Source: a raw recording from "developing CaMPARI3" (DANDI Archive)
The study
CaMPARI is a fluorescent calcium sensor that violet light converts permanently from green to red while calcium is high. It also dims reversibly on binding calcium, the opposite sign to GCaMP. To develop CaMPARI3, the authors expressed CaMPARI1 and candidate variants in mice with viral vectors and compared them by two-photon imaging of living visual cortex.

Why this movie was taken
It is one of many recordings comparing variants. Living mouse phpV14-1 (P60, sex unknown) expresses CaMPARI1 variant 14 after retro-orbital injection of a PHP.N-capsid virus. Imaging was at 950 nm, 150 µm deep by the recording's name, during visual stimulation of unstored type and timing. Left: fluorescence, darker when calcium rises. Right: same area, with the fall below each pixel's 85th percentile in noise units, white for dimming. The clip runs 0 to 59.6 s, 150 frames 0.4 s apart, each averaging 12 raw frames (1-1800 of 9640). It is a 172x172 px crop enlarged 2-fold, smoothed in space and time; scale not recorded. Crop and excerpt were chosen using the authors' traces, not at random. Motion and bleaching are uncorrected; these, stray light, vessel shadows and flickering noise can mimic signals.

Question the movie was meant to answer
Does this variant's fluorescence change in the imaged tissue during visual stimulation, and if so where, when and how reversibly?

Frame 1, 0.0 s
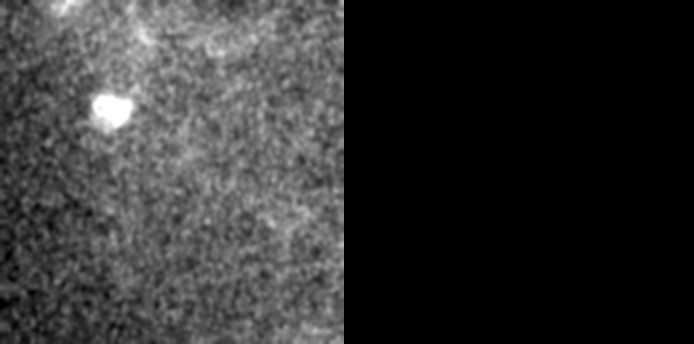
The system is upper visual cortex in a living mouse, probably layer 2/3 at 150 µm, where cell bodies sit in neuropil, a dense weave of dendrites, axons and glial processes. When a neuron fires, voltage-gated channels admit calcium; pumps, exchangers and buffers then clear it, usually over hundreds of milliseconds to seconds. In CaMPARI, calcium-loaded calmodulin grips its partner peptide and alters the chromophore's surroundings, so the unconverted green form dims and should recover once calcium unbinds. Visual stimulation therefore tests whether active cells or neuropil darken and return. This is the reversible response, separate from permanent violet-driven conversion.

At the start, one compact structure far outshines its surroundings, probably a strongly expressing cell body, though an autofluorescent deposit is possible and no nucleus or processes can be made out. Its brightness reflects sensor amount as well as calcium, so it does not by itself mean the cell is quiet, and its near-white display could hide modest dimming. The weaker grainy signal around it is probably sensor in neuropil, fainter along one side where expression is lower or a vessel blocks light. The dimming map is blank, so no area is yet detectably below its own bright baseline.

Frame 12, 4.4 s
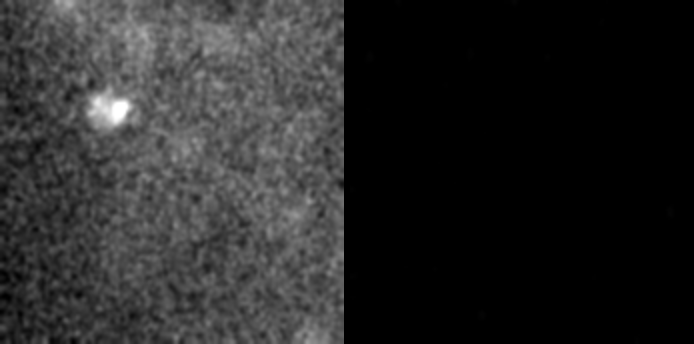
The presumed cell body loses fluorescence over these four seconds, without a sudden drop or any recovery, and it does not fade alone. The surrounding neuropil, a neighbour cut by the field edge and a faint patch between the two all fade together from the first frame. Calcium rising at once in every structure, labelled strongly or weakly, is unlikely; sensor bleaching or switching to a light-driven dark state as scanning begins fits better. A small focus shift could contribute.

Within the body the loss looks uneven: the larger part fades to a grainy grey, while a compact spot at one edge stays near-white, so the structure I treated as a single compact body has at least two parts. The spot could be densely packed sensor, an autofluorescent deposit such as lipofuscin, or part of a neighbouring cell, and its saturated display hides some fading. The dimming map shows only scattered faint specks and none of this loss, because the tissue began above its own 85th-percentile reference. Stimulus-driven calcium remains unproven.

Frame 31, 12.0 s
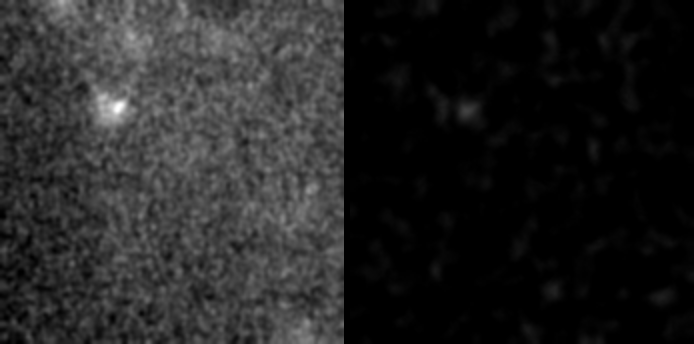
The presumed cell body keeps losing fluorescence slowly until about 10.8 s, then drops more clearly by 12.0 s, when its near-white spot shrinks. The spot therefore fades too, although its saturated display hid this earlier. That makes a wholly stable deposit less likely, but does not prove that the spot contains sensor.

The neighbour at the field edge dims first and alone, around 5 s, and is back by about 7 s. Calcium entering and leaving that cell could do this, but only part of it is in view, so a small shift across the field edge could too.

The body's slow phase still fits bleaching or dark-state switching. The faster step is its first candidate for calcium-bound CaMPARI dimming, as an influx through voltage-gated channels during firing could cause it within about a second. However, the neuropil darkens by roughly 2% over the same second, with faint scattered map marks. Shared visual input to many axons and dendrites could do this, but so could a focus shift or a fall in excitation light. Recovery of the body is not yet visible.

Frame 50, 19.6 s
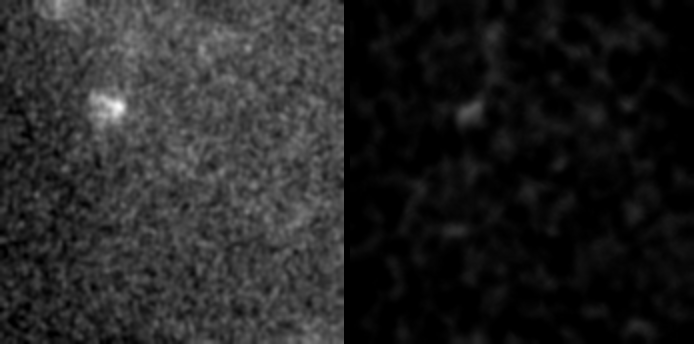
The bright spot on the presumed cell body now shows reversible dimming. It stays reduced through 13.2 s, then regains size and brightness by 14.4 s while its mark on the dimming map nearly disappears. Bleaching cannot recover this way. Calcium leaving CaMPARI as pumps and exchangers clear the cytosol could restore fluorescence within about a second, but so could tissue moving back into focus. A shallower dip follows around 15.6 s and is mostly over by 17.2 s, before the spot falls again by 19.6 s with the map marking it once more. The larger part of the body shares these changes more weakly. In this last fall the body's outline also changes, as its far edge stands out more, which favours movement or a focus shift at least in part.

The neuropil does not recover with the spot at 14.4 s: the small loss that came with the first dimming persists, and the tissue keeps darkening slowly toward 19.6 s. That lasting part fits continued bleaching or dark-state loss better than a shared calcium response. Without stimulus times, a visual response is still unproven.

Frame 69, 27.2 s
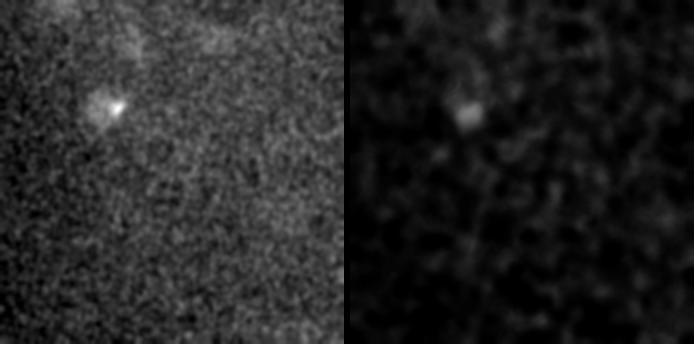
The presumed cell body completes a second, longer reversible dimming. Its bright spot, already falling at 19.6 s, reaches a low around 21.6-22.0 s, partly recovers by 23.2 s and is compact and bright again by 24.8-25.6 s. At its low the spot has lost roughly a third of its signal above the local background since 14.4 s, and the rest of the body about a fifth. A calcium rise in a firing neuron, followed by clearance over 2-3 seconds, could produce this sequence. The change is far larger in the body than around it, which argues against a fall in excitation light, and its recovery excludes bleaching as the sole cause. By 27.2 s the spot has begun another fall.

The neighbour at the field edge weakens slightly by 22.0 s but is dimmest around 23.6-24.0 s, when the body is already recovering, and weakens again near 27 s. Separately active cells, or tissue shifting in depth, could give these different times.

The map's quiet neuropil near 26.0 s reflects a brief brightening of the whole field by about 1%, lost again by 27.2 s. It does not cancel the slow background decline, and light, focus or shared neuropil activity could cause it.

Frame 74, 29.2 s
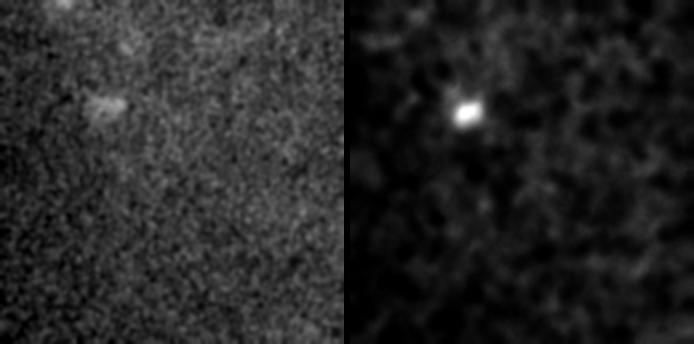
The bright spot on the presumed cell body undergoes its strongest local dimming so far: already falling at 27.2 s, it fades quickly from 27.6 to 28.4 s, then stays low through 29.2 s, with its dimming-map mark saturated and no recovery yet. Bursting activity with calcium held high could produce this fall and plateau, as calcium-bound CaMPARI stays dim while influx balances clearance.

The dimming is not confined to the spot. Since 25.2 s the spot has lost a little over half of its signal above the local background, and the rest of the body about a third. Calcium spreading through one soma would dim both, although by more similar fractions. A separate compartment or cell with its own calcium rise, or a small bright feature slipping out of focus, would account for the difference.

Simple sideways movement cannot: the whole body loses light, not just its sharpness, and the spot stays within a short distance of its usual place. Movement in depth remains possible, since the body's outline flattens. The neighbour at the field edge brightens from 28.0 s, which rules out a general loss of excitation light. The neuropil is only slightly darker.

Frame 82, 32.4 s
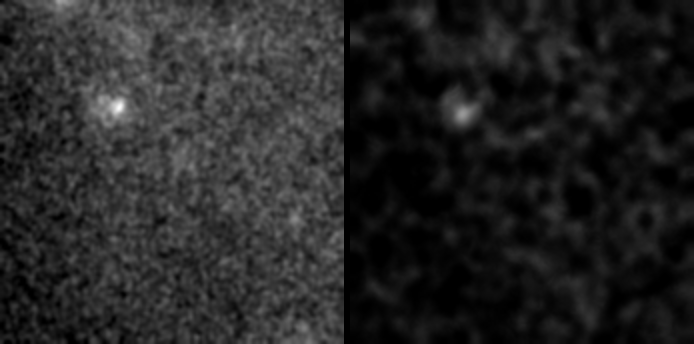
The presumed cell body is recovering from its strongest dimming. The bright spot stays low at 29.6 s, begins to return by 30.4 s and is compact and near-white again by 32.4 s, but a weaker mark on the dimming map shows that recovery is incomplete. A fall within about a second, a short plateau and a slower return fit calcium entering during firing and then being pumped out. Bleaching alone cannot do this.

The neighbour at the field edge dims around 30.4-30.8 s, while the spot is already recovering, then partly brightens by 32.4 s. Two cells active at different times could explain this, but so could tissue moving in changing directions, since the spot also regains its sharp contrast with the rest of the body.

A faint streak reaches from the body at 30.8-31.2 s. It could be a dendrite sharing the calcium rise, but no process shows in the fluorescence, and it soon breaks into background-level patches, so noise is as likely.

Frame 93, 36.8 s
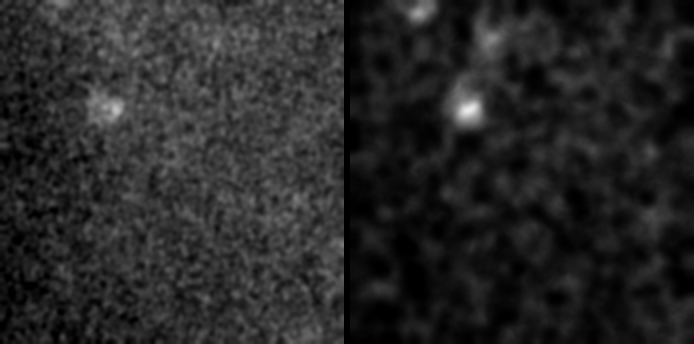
The presumed cell body nearly completes its recovery, then dims again. Its bright spot stays near-white through about 35.2 s while the dimming map keeps only a weak band along one edge. The spot shrinks by 36.0 s and falls to grey by 36.8 s, with a strong local mark and no recovery yet. A neuron firing again, with calcium binding CaMPARI faster than pumps remove it, could cause this repeated fall over 1-2 seconds.

This time other structures dim too: the neighbour at the field edge and a patch between it and the body both gain map marks by 36.8 s. Shared input could make nearby cells active together, but a focus shift would also dim several structures at once, much as at 22.0 s. Movement gains support from the body's changing outline, including striping around 34.0-34.4 s that suggests displacement during scanning. Most neuropil stays at background level, which argues against a large loss of excitation light.

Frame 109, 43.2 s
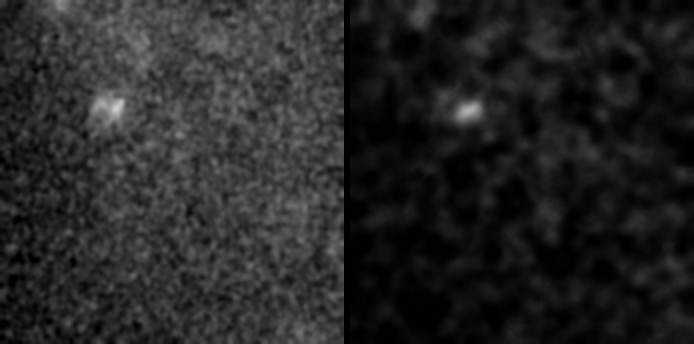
The presumed cell body stays below its bright baseline for the whole interval, the longest dimming so far, with only partial, fluctuating recovery. Its bright spot regains some contrast by 38.0 s, blurs at 38.8 s, is compact again at 40.0 s, greys by 41.6-42.0 s and partly returns by 43.2 s, when the dimming-map mark is weaker. Repeated firing could do this if each calcium influx arrived before pumps had cleared the last, keeping part of the CaMPARI calcium-bound.

Movement still competes strongly. At 40.0 s the mark lies mostly beside the refocused spot, and afterwards it changes shape with the body's outline. Gradual bleaching could add a lasting loss, but not the rebounds. The neighbour at the field edge loses most of its mark by 38.0 s while the body stays dim, then dims again at 41.2-42.0 s. That partial independence fits separately active cells, or shifts in varying directions.

Averaged across the field, the neuropil is also slightly darker, by about 1-2%, until it begins to brighten near 43 s with the body. This could be weak shared input, but a change in focus or excitation would look the same, so visual drive remains unproven.

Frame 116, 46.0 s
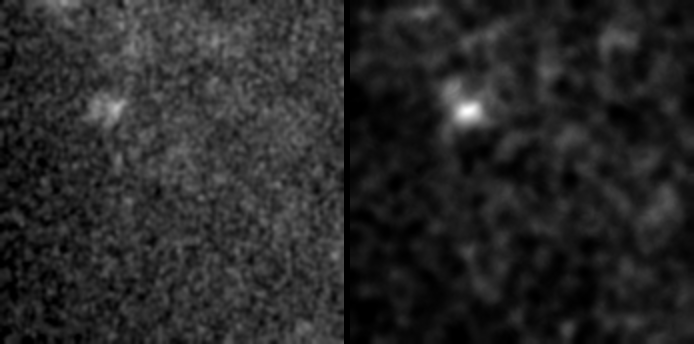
The presumed cell body nearly recovers from its long dimming, then starts another. Its bright spot is compact and near-white again at 44.0-44.8 s, as bright as at 35.2 s, with only a weak dimming-map mark, so little of the loss since then was lasting bleaching. It then fades through 45.2 s to grey by 46.0 s, with a strong mark and no recovery yet. Calcium clearance followed by renewed firing could cause this.

This fall also marks the body's opposite part, though more weakly, as calcium rising through one soma would. The neuropil follows in miniature: averaged across the field it is about 2% brighter at 44.0 s than at 42.0 s, and has lost this again by 46.0 s. Part of the quiet map at 44.0 s therefore belongs to the whole field. Synaptic input shared with the cell could darken the neuropil, as could a focus shift or falling excitation, although the body dims far more than its surroundings.

The neighbour at the field edge stays marked at first while the body recovers, then loses most of its mark by 44.8 s, again out of step. Visual drive remains unproven.

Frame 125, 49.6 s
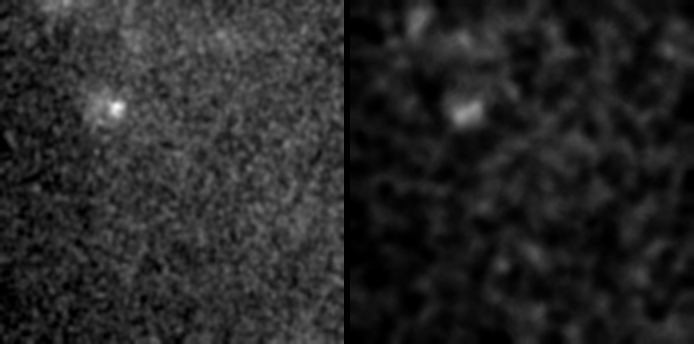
The presumed cell body completes another reversible dimming, with a mildly asymmetric course. Its spot bottoms out around 46.4-47.2 s with a saturated dimming-map mark. The mark then weakens steadily from about 47.6 s, and the spot is compact and near-white again by 49.6 s. The main fall took one to two seconds and the return somewhat longer, about two and a half. A burst of firing, then pumps and exchangers clearing calcium, would give this brief plateau and smooth return. The body stays roughly in place while the mark fades, which favours calcium somewhat more than the erratic changes around 40 s did.

Focus drift could still recover gradually, and the residual mark at 49.6 s lies mainly along one flank of the spot. The opposite part stays somewhat dim as the spot recovers.

The neighbour at the field edge darkens too, but about a second later: it is lowest around 47.2-48.0 s, when the body has already turned, and is largely back by 49.6 s. Separately timed activity would do this, and falling excitation alone cannot explain both. The neuropil stays slightly dark and regains little.

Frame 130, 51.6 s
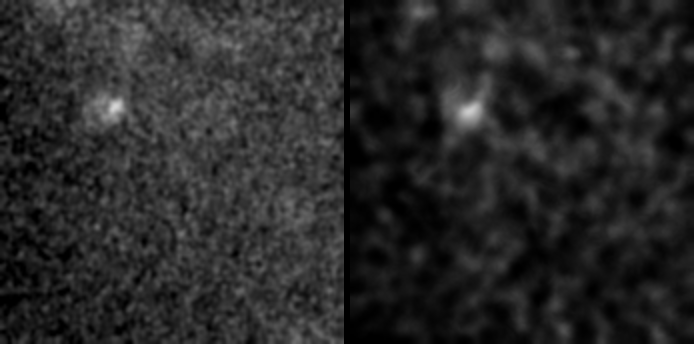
The presumed cell body starts dimming again before its recovery is complete. The dimming-map mark is weakest around 49.6-50.4 s, then strengthens gradually through 51.6 s as the bright spot greys, though the spot stays distinct. Renewed firing could add calcium before pumps clear the last of it, and this shallower, slower fall than at 27.6-28.4 s would suit sparse spikes rather than a strong burst.

The spot also elongates and tilts from 50.4 s, when the mark spreads toward the body's opposite part. Calcium filling one soma would spread this way, but a small displacement or defocus would also smear a bright spot and dim its peak.

The patch between the body and the neighbour darkens first, around 50.4-50.8 s, when the neighbour itself is nearly clear of its mark; the neighbour dims by 51.6 s, alongside the body. One streak leaving the mark at 51.2-51.6 s lies on a very faint process that runs from the spot's side of the body toward the patch, so it may be a dendrite dimming with its cell. The other streaks match no process. The neuropil changes little.

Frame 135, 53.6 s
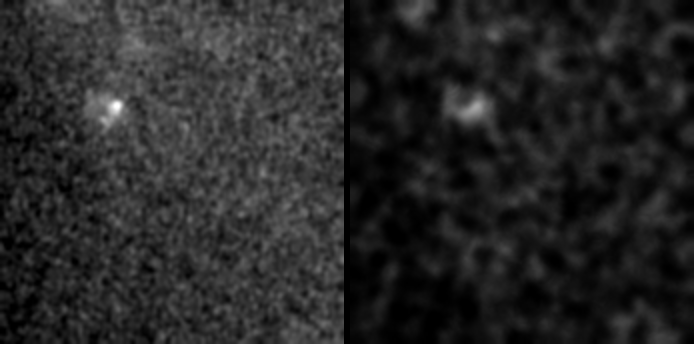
The presumed cell body reaches the bottom of its gradual dimming around 52.4-52.8 s, then begins to recover. Its bright spot is greyest there, sharpens by 53.2 s and is compact and near-white by 53.6 s, while the dimming-map mark weakens but persists. Sparse firing that gradually loads CaMPARI with calcium, then stops so that pumps can clear it, could do this.

However, the spot falls over about three seconds and regains its peak in under one, the reverse of the quick influx and slower clearance expected from a burst. That favours refocusing or displacement for at least part of this event. The remaining mark curves beside the spot and into the body's opposite part, which could be calcium not yet cleared from one soma or a shifted outline.

The neighbour at the field edge keeps a faint mark throughout, and a patch between it and the body loses most of its own by 53.6 s. Neuropil marks remain weak and changeable, so a shared visual response is still unproven.

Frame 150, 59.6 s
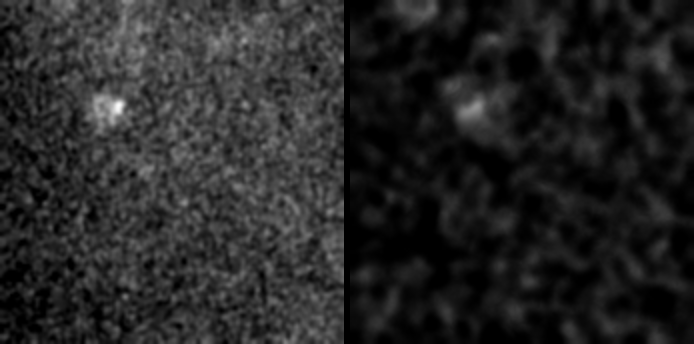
The presumed cell body goes through one more reversible dimming, then slips slightly as the clip ends. Its bright spot greys by 55.6 s, stays low with the strongest dimming-map mark around 56.8 s, begins recovering by 57.6 s and is near-white by 58.4 s. Firing that loads CaMPARI with calcium, followed by clearance over 1-2 seconds, fits this course. The map mark at 58.4 s is weak but present, and the spot stays dimmer than at its recoveries near 14 and 25 s, so a modest lasting loss underlies the reversible changes, probably from bleaching.

Movement still competes. The body looks rounder at 58.4 s, with the spot inside its outline, which suggests one soma, but its shape changes again by 59.6 s as a moderate mark returns. The neighbour at the field edge and the patch between also dim around 56.8 s; the neighbour recovers by 57.6 s, before the body.

This excerpt therefore shows repeated, reversible dimming centred on one structure. The neuropil follows it only faintly, darkest near 56.8 s and about 2% brighter by 59.2 s. Calcium is plausible, but movement in depth is not excluded and a link to vision remains unproven.

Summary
CaMPARI in visual cortex reports calcium by dimming (PMC9871923): calcium enters a firing neuron, calmodulin binds it and the green form darkens, then brightens as pumps and exchangers clear it. Here one presumed cell body, with a bright spot at one edge and a very faint process, stands out against weakly labelled neuropil. It fades quickly over the first ten seconds, as do the neighbour, the patch between them and the whole neuropil, and none returns to its first brightness. Bleaching or switching to a dark state as scanning begins probably explains most of this.

The spot then dims and recovers repeatedly: low around 12.0-13.2 s and back by 14.4 s, with a shallow dip at 15.6 s; low at 21.6-22.0 s and back by 24.8-25.6 s; sharply low at 28.4-29.6 s and largely back by 32.4 s; fluctuating below baseline from 36.8 s, near recovery at 44.0-44.8 s; low at 46.4-47.2 s and largely back by 49.6 s; low at 52.4-52.8 s and partly back by 53.6 s; low from 55.6 to 57.2 s and back by 58.4 s. Successive recoveries fall slightly short, by about a fifth in all between 14 and 58 s. A neighbour at the field edge changes partly out of step.

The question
The movie answers this partly. Fluorescence does change, mainly in one presumed cell body, with weaker changes in its neighbour and the patch between. Dimmings develop over about one to three seconds and usually reverse within seconds. In the deepest, from 25.2 to 28.8 s, the spot loses about 55% of its signal above the local background and the rest of the body about 33%. The neuropil rises and falls faintly with the spot, changing only about a twentieth as much. Two comparison recordings show similar weak sharing, which could reflect common input, focus or excitation.

Sideways movement alone cannot explain the deep dimmings, because light is lost from the whole body and its peak stays nearly in place. Movement in depth can still imitate calcium. Shifts of several microns occur in awake mice and change small structures more than whole somata (PMC7318612). Without stimulus times, no dimming can be tied to vision.

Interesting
1. The early fade is field-wide and lasting, while later dimmings reverse. Two other recordings of this variant, one from the same mouse, show no such fade when their excerpts begin mid-session. That favours a light-driven loss at scan onset over calcium; I am fairly confident of this, unsure whether bleaching or a dark state dominates. Varying laser power and adding dark pauses would distinguish them.

2. The spot dims by a larger fraction than the rest of the body. In another mouse with this variant, different parts of one cell dimmed by similar fractions, roughly 30-40%, as shared calcium should. The spot could be a separate compartment, such as the base of the faint process, another cell, or the feature most sensitive to focus. Confidence is low. A finer z-stack, with a calcium-insensitive red marker imaged alongside to report movement, would test this.

3. The deepest lows are about 7-10 s apart, with smaller dips between, and the neighbour is partly out of step, as around 23.6 s, 30.4 s and 47.6 s. Spontaneous firing, repeated stimuli or shifting tissue could do this. Published CaMPARI2 recordings used 4 s gratings with 8 s blanks (PMC6202339), but the timing here is unknown and a minute is too short to establish a rhythm. Motion-corrected traces of the full recording, compared with logged stimuli, running and simultaneous electrical recording from the cell, would separate these.

